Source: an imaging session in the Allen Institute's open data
# While the picture stands still, inhibition in visual cortex keeps moving

A pattern of stripes that stays on a screen for ten or twenty seconds might be expected to fade from the cortex. Among the inhibitory neurons of this mouse's primary visual cortex, it set off a slow sequence instead. Most cells answered the new pattern with a brief burst. Over the next five seconds, many grew increasingly selective for where its bars lay. Then, if the pattern stayed, more than a quarter of the cells climbed to a high level of activity, which collapsed at the next change.

The mouse added an experiment of its own. For 22 minutes it sat and licked. Then, within seconds, it began to run, and it kept running for most of the remaining 38 minutes. The late climb was clear only in the running period. The cells' preferences among the patterns changed too, but over many minutes.

## The circuit and the task

Cortical inhibition comes from several families of cells. Parvalbumin (PV) cells inhibit the bodies of excitatory neurons, and somatostatin (SST) cells inhibit their dendrites. VIP cells and SST cells inhibit each other. Layer 1, at the surface, has its own inhibitory cells, which act on the dendritic tips where feedback from other areas arrives.

In this female mouse, four and a half months old, inhibitory neurons of all families carried the calcium indicator jGCaMP8s. Eight planes, 400 µm wide and 32 to 300 µm deep, were imaged about eleven times a second. They held 547 cells, counting those seen in two planes only once. The label does not distinguish families, so every assignment to a family below is a guess. Activity is given as percent fluorescence above baseline (ΔF/F), and differences as percentage points. Shading around curves is the standard error across trials.

The mouse, head-fixed on a running wheel, was at an early stage of learning to detect visual changes. A stationary grating stayed on the screen and turned by 90 degrees at unpredictable times, 264 times in all. A prompt lick earned water, and a premature lick postponed the change. Fourteen changes came with free water and were not scored. There were four gratings, in two pairs related by a half turn. A half turn preserves orientation but can move the bars, so I treat them as horizontal and vertical gratings, each in two positions, or phases, A and B. That reading rests on the logged angles and the usual display convention, since the images themselves were unavailable.

While sitting, the mouse licked 73 times a minute and spoiled 500 trials. It responded to all 38 scored changes, but such constant licking could earn most of those rewards by luck. While running, at 19 cm/s on average, it licked 14 times a minute. It then responded to 40 of 212 changes, and to 1 of 30 sham changes in which the screen stayed the same. Results come from the running period unless stated otherwise.

## A quarter of the cells climb during a long wait

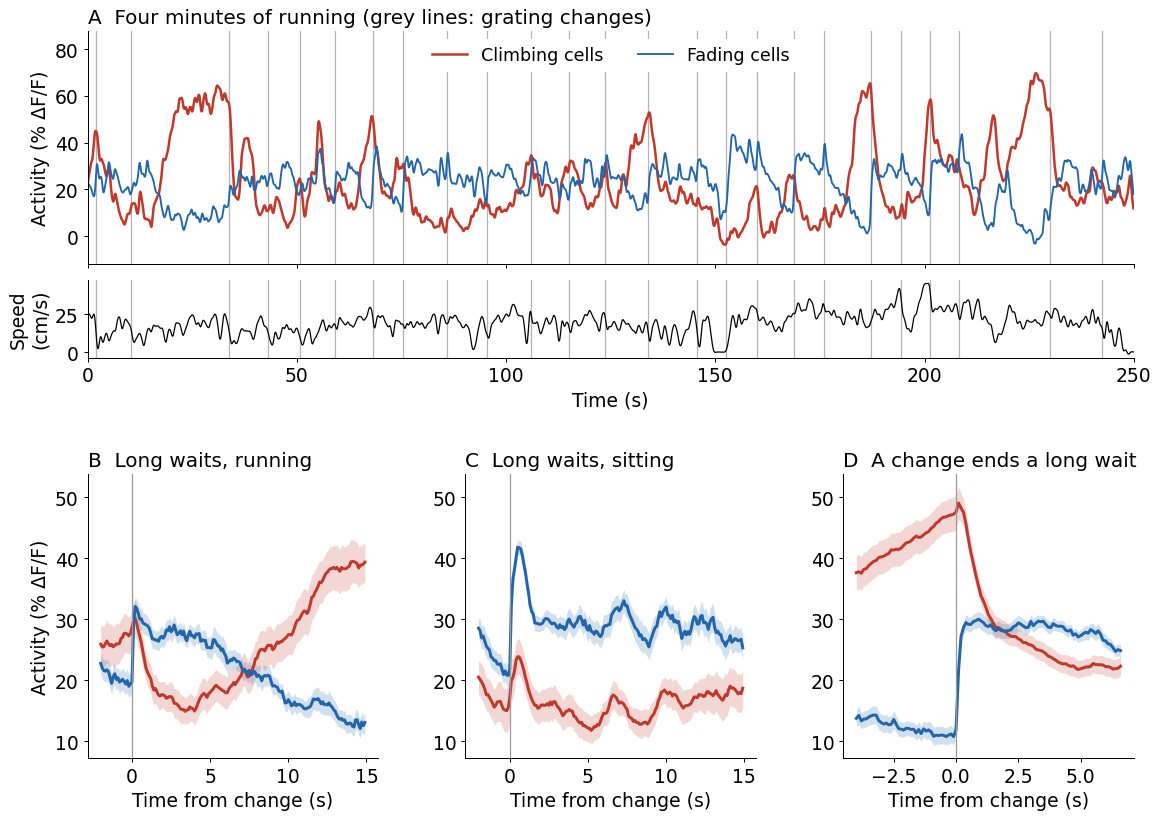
During running, changes came a median of 8.4 seconds apart, but 27 waits lasted more than 15 seconds. In those waits, 152 cells (28%) were reliably more active at 12–15 seconds than at 4–7 seconds. Their mean activity doubled, from 18% to 38%, and was halfway up at about 10 seconds. Another 34 cells (6%) faded over the same stretch, from 25% to 14%. At randomly shifted times, more than three cells qualified as climbing in under 1% of tries. The climbing group also rose in 35 of 41 shorter waits that played no part in choosing it.

Climbing cells were most common between 88 and 186 µm, where they made up 39% of the population. They made up 24% of deeper cells and only 3% of the shallowest plane. Those at 186–268 µm reached their halfway point about 1.6 seconds before those at 88 µm, although the deepest plane broke this order.

Movement does not account for the climb. Speed was 20 cm/s early in these waits and 19 cm/s late, and the group rose by 17 points even in waits without premature licks. Time since the last change predicted 21% of the group's variance in held-out stretches of the running period, while speed and licking predicted none. The rise was six times larger in the cell bodies than in the surrounding mesh of fibres, the neuropil. Arousal that leaves speed unchanged remains possible, because there was no pupil record.

The same cells hardly climbed while the mouse sat. Across 32 equally long waits they rose by 4 ± 3 points, against 20 ± 3 during running. They did respond to the sitting mouse's few short walks, reaching 42% against 8% at rest. The climb may therefore need the drive that locomotion gives to cortex. But the mouse switched state only once, so frequent licking or time in the session could also explain the difference.

## A change reverses the balance, but the climb is a poor clock

When a change ended a wait of more than 12 seconds, the climbing cells dropped from 46% to 25%, completing half of the fall in one second. The fading cells jumped from 11% to 29%. The drop occurred on 37 of 40 such changes and was just as large when the mouse missed the change and got no water. After sham changes, the cells kept climbing. A new grating is therefore enough to reset them, without any reward.

It is tempting to read the climb as expectation. In well-trained mice, VIP cells ramp up between flashes of familiar images, ramp further when a flash is omitted, and are suppressed when the image arrives (Garrett et al., 2020, eLife). The present cells behave similarly over a much longer interval, in a task with no flashes at all.

Two results count against a useful timer, however. First, the climb depended on which grating was showing. By ten seconds, at similar running speeds, the cells had risen 11 to 17 points under three of the gratings, but only 1 point under horizontal A, where any climb came later. Second, the climb brought no measurable advantage. The group's activity just before a change was about the same for hits and misses (26% and 28%), and it did not predict how strongly the other cells responded.

Slow release from inhibition seems the more likely mechanism. Other work, using drifting gratings, shows that high contrast suppresses VIP cells and drives SST cells (Millman et al., 2020, eLife). During a prolonged stimulus, most SST responses decline while VIP and PV responses grow (Heintz et al., 2022, Nature Communications). My guess is that many climbing cells are VIP cells, pushed by running but held down by SST cells until those adapt. Each new grating would restore the restraint. The support here is modest. The climbing and fading groups mirror each other more closely in the four minutes pictured than they usually did, and once elapsed time, grating and speed were allowed for, they were only weakly opposed (correlation −0.15). The 34 fading cells are unlikely to be the whole cause.

## Cells become selective for where the bars lie

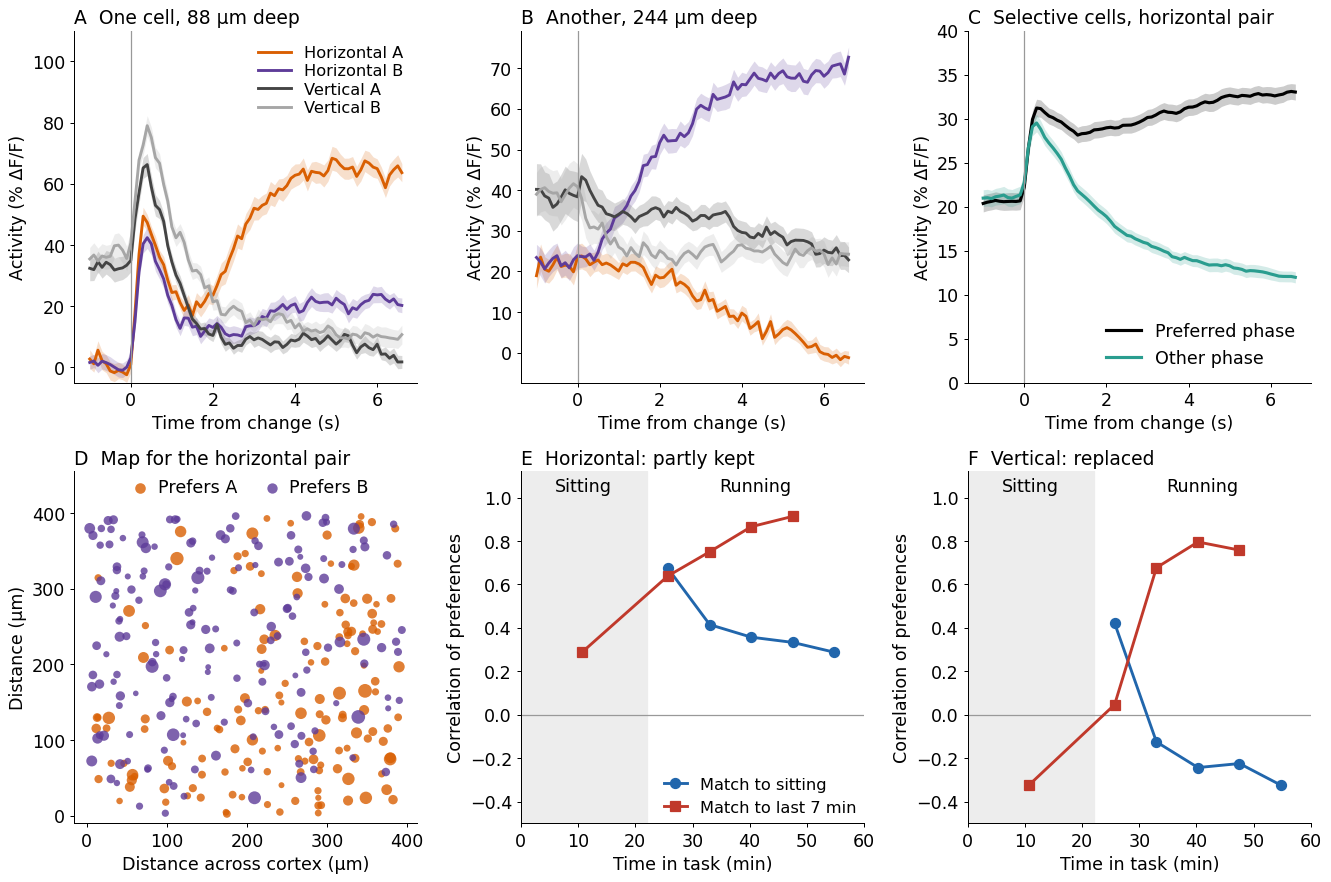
Inhibitory neurons are often described as pooling their neighbours' activity, which should blur the difference between two gratings of the same orientation. Yet 4 to 7 seconds after a change, 398 cells (73%) distinguished the two phases of at least one orientation, even allowing for speed, reward, the previous grating and drift. The horizontal pair separated 332 cells and the vertical pair 207. Across the population, the difference between the two horizontal phases was nearly twice that between the average horizontal and the average vertical response.

This preference grew slowly. Among cells selective for the horizontal pair, the gap between the two phases was 3 points at half a second and 21 points at 6.5 seconds, taking two seconds to reach half its size. Some cells gave nearly the same opening burst to both gratings, subsided, and then rose again for only one. On average, though, the gap opened from below. Activity under the preferred phase edged from 31% to 33%, while under the other phase it sank from 28% to 12%. A sluggish indicator is an unlikely cause, because the gap halved within 0.7 seconds once the grating was replaced.

The population thus held a continuous record of what was on the screen. Its sustained activity identified which of the four gratings was present on 98% of held-out presentations, where chance is 25%. It was still correct 12–15 seconds into all 27 long waits. The opening burst already allowed 90% accuracy, but cells' early and late preferences for the horizontal pair were only loosely related (correlation 0.3). The sustained pattern was more than an enlarged copy of the burst.

Preferences for the horizontal pair formed a rough map. In the third of the field at one end of a diagonal, 20% of selective cells preferred phase A. In the opposite third, about 250 µm away, 73% did. The gradient ran in a broadly similar direction in seven of the eight planes. Position explained only 10% of the variation between cells, so neighbours often disagreed. The neuropil showed a smoother version of the map, but its signal was six times too small to account for the cells' preferences. The vertical pair produced at most a faint gradient.

Because neighbouring patches of visual cortex view neighbouring parts of the screen, the map is probably an imprint of the bars themselves. Some cells face a bright bar, others a dark one, and a change of phase alters who faces which. My guess is that the change itself excites cells broadly, and that as this drive adapts, only cells facing a favourable bar stay active. Those that rise again may have excitatory synapses that strengthen with use, as those onto SST cells are known to do.

## Preferences drift over minutes

Between sitting and running, the cells' phase preferences correlated at only 0.47 for the horizontal pair and −0.14 for the vertical pair. The second value is rough, because one vertical grating appeared only five times during sitting.

The preferences did not simply switch when the mouse set off. In the first seven minutes of running they still resembled those of sitting, at 0.67 for the horizontal pair and 0.42 for the vertical pair. By the last seven minutes, that resemblance had fallen to 0.29 and −0.32. Vertical preferences were replaced within the running period itself: those of its first and last seven minutes were unrelated (0.05), while horizontal ones still agreed at 0.64. Most of the change was over about ten minutes into the run. Later seven-minute stretches agreed with one another at 0.75–0.91 for the horizontal pair and 0.68–0.80 for the vertical pair. Slipping focus is an unlikely cause, since cells whose resting brightness held steady drifted just as much.

The simplest explanation may lie in the eye. In the published protocol each bar is 12.5 degrees wide, and head-fixed mice make mainly horizontal eye movements of 10 to 20 degrees (Meyer et al., 2020, Current Biology). If this mouse's resting gaze crept sideways as it settled into running, vertical bars would move across the cells' receptive fields more than horizontal ones. That fits the pattern, but without eye tracking it remains a guess. A slow change in the inputs that drive these cells could also contribute, for the mouse sped up from 14 to 25 cm/s over the same period.

## Missed changes reach both the cortex and the legs

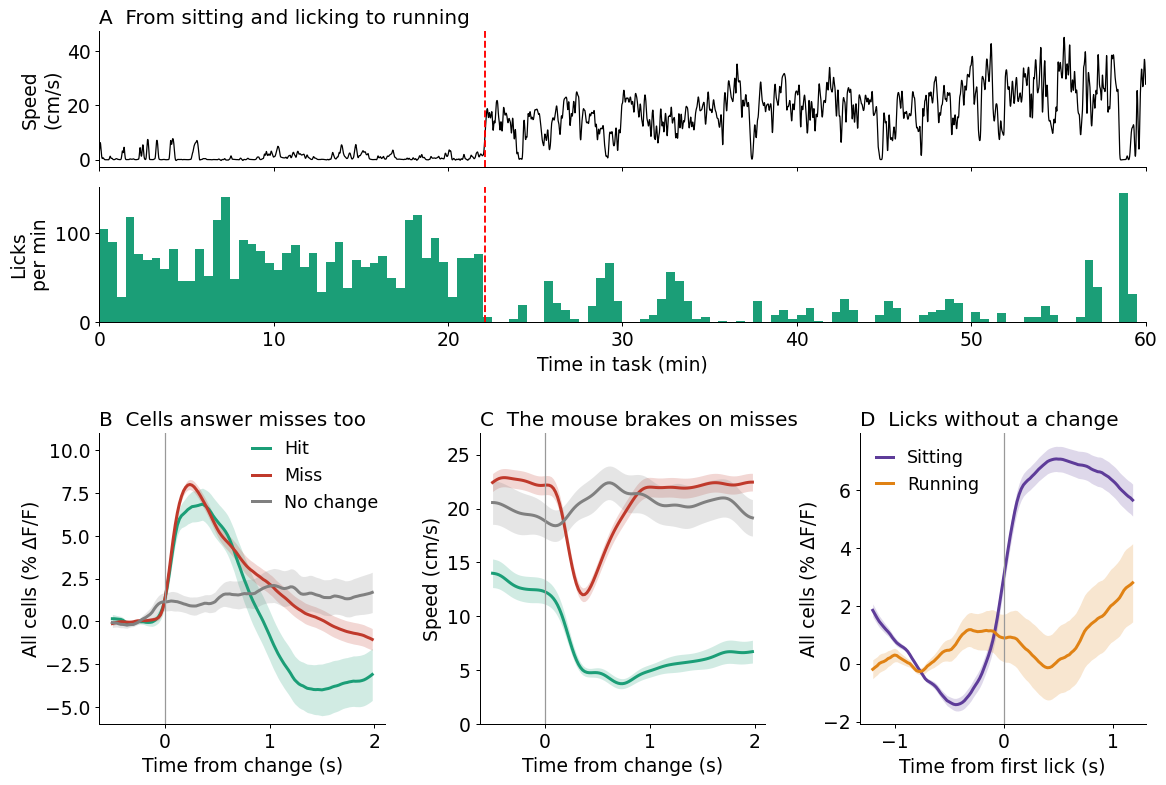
The running mouse missed four changes in five, but its inhibitory cells registered nearly every one. On missed changes, 398 cells (73%) gave a brief burst and 47 (9%) were suppressed. No cell responded reliably to sham changes. The typical responding cell was halfway up about 80 ms after the change and peaked near 280 ms. The burst was about the same size on hits and misses, 9.5 and 10.3 points among responding cells.

The mouse's legs registered the changes too. On 90% of misses it slowed, on average from 23 to 13 cm/s, and it was back to speed within about a second. Sham changes caused no slowing. Braking was halfway complete at about 220 ms, well after the cells had risen, and the burst was no smaller on the 13 misses with little or no braking. The burst is therefore very probably visual.

What distinguished a hit was the animal's prior state. It was already moving more slowly before hits, at 13 cm/s against 23 before misses. At this stage of training, the weak link appears to lie between registering a change and deciding to lick. Whether the braking is an innate pause or the beginning of a learned response cannot be told from one session.

## In the sitting mouse, starting to move recruits almost every cell

Before it began to run, the mouse started a bout of licking about every 2.7 seconds, usually with a twitch of the wheel. Across 317 bouts that occurred away from any change, 494 cells (90%) became more active and only 16 became less so. The average rise was 6.4 points, close to the 7.1 points that a missed change produced across all cells during running. It began about 0.3 seconds before the tongue touched the spout and was halfway up at contact. Cells that responded strongly to changes tended to respond strongly here too (rank correlation 0.55).

During running, 43 comparable bouts, for which the mouse usually slowed, produced a rise of only 0.3 points. Even in the sitting period, the rise was 8 points when the wheel had been still and under 1 point when it was already moving. The surge is therefore unlikely to be a signal for licking as such. More probably it marks the step from stillness into action. Locomotion is known to recruit PV, SST and VIP cells together during visual stimulation (Pakan et al., 2016, eLife), and each bout may briefly engage the same drive.

From a still start, the surge grew with the twitch, from 5.5 points for the smallest third of twitches to 9.9 for the largest. Movement of the brain under the microscope could contribute, but it should brighten some cells and dim others, whereas nearly all brightened. The surge was a diffuse signal, strong in the neuropil as well, and an accompanying eye movement could have added a visual component. Either way, much of the fluctuation in this sitting mouse's visual cortex followed its own actions.

## Layer 1 answers late and favours one orientation

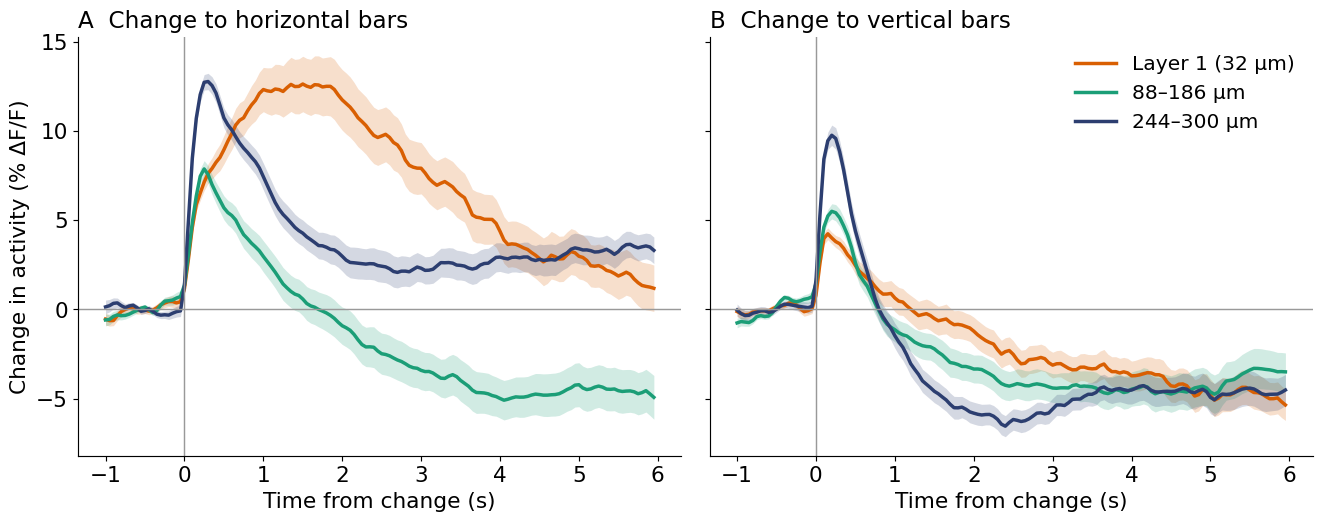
The opening burst was strongest at depth. Its median size was 8.6 points at 244–300 µm, against about 3 points in the shallower planes. This fits stronger feedforward excitation near layer 4, or a larger share of PV cells there.

The 74 cells at 32 µm, in layer 1, had a second and slower response. After a change to horizontal bars, their mean activity peaked at about 1.5 seconds. The plane at 88 µm peaked at 0.7 seconds, and all deeper planes at 0.25–0.3 seconds. Around two seconds after the change, 43 of the layer 1 cells (58%) were reliably elevated. The layer as a whole stood 12 points above its starting level, compared with 1 point below it after a change to vertical bars.

Both horizontal phases gave a similar average response, and the bias held early and late in the running period. It appeared on misses, so it needed no reward, and its size did not follow changes in speed. Deeper cells shared the bias at less than half the strength: at two seconds, 51% of them were more active under horizontal bars and only 5% under vertical ones. Layer 1 stood apart when the mouse took up running, as 39% of its cells lost more than 5 points of activity, compared with 11–15% deeper down.

Other work shows that layer 1 interneurons deliver prolonged inhibition to the dendritic tips of excitatory cells and receive inhibition from SST cells (Abs et al., 2018, Neuron). Their late response here could close a gate on feedback for a few seconds after certain changes. Why horizontal bars should do this is unknown. Because the bias ran through all depths, it may come from input shared across the layers, or simply from the way these bars fell on this small patch of the visual map.

## What this session suggests

In this one mouse, while it ran, the make-up of inhibition depended on how long the picture had been there. Deep cells responded most in the first half second, layer 1 followed, selectivity for bar position built up over five seconds, and the climbing cells rose at around ten. Excitatory neurons were not recorded, so the effect on the cortex's output is unknown. The clearest test of the proposed mechanism would be to identify these cells molecularly: the climbing group should be rich in VIP cells, and the fading group in SST cells.

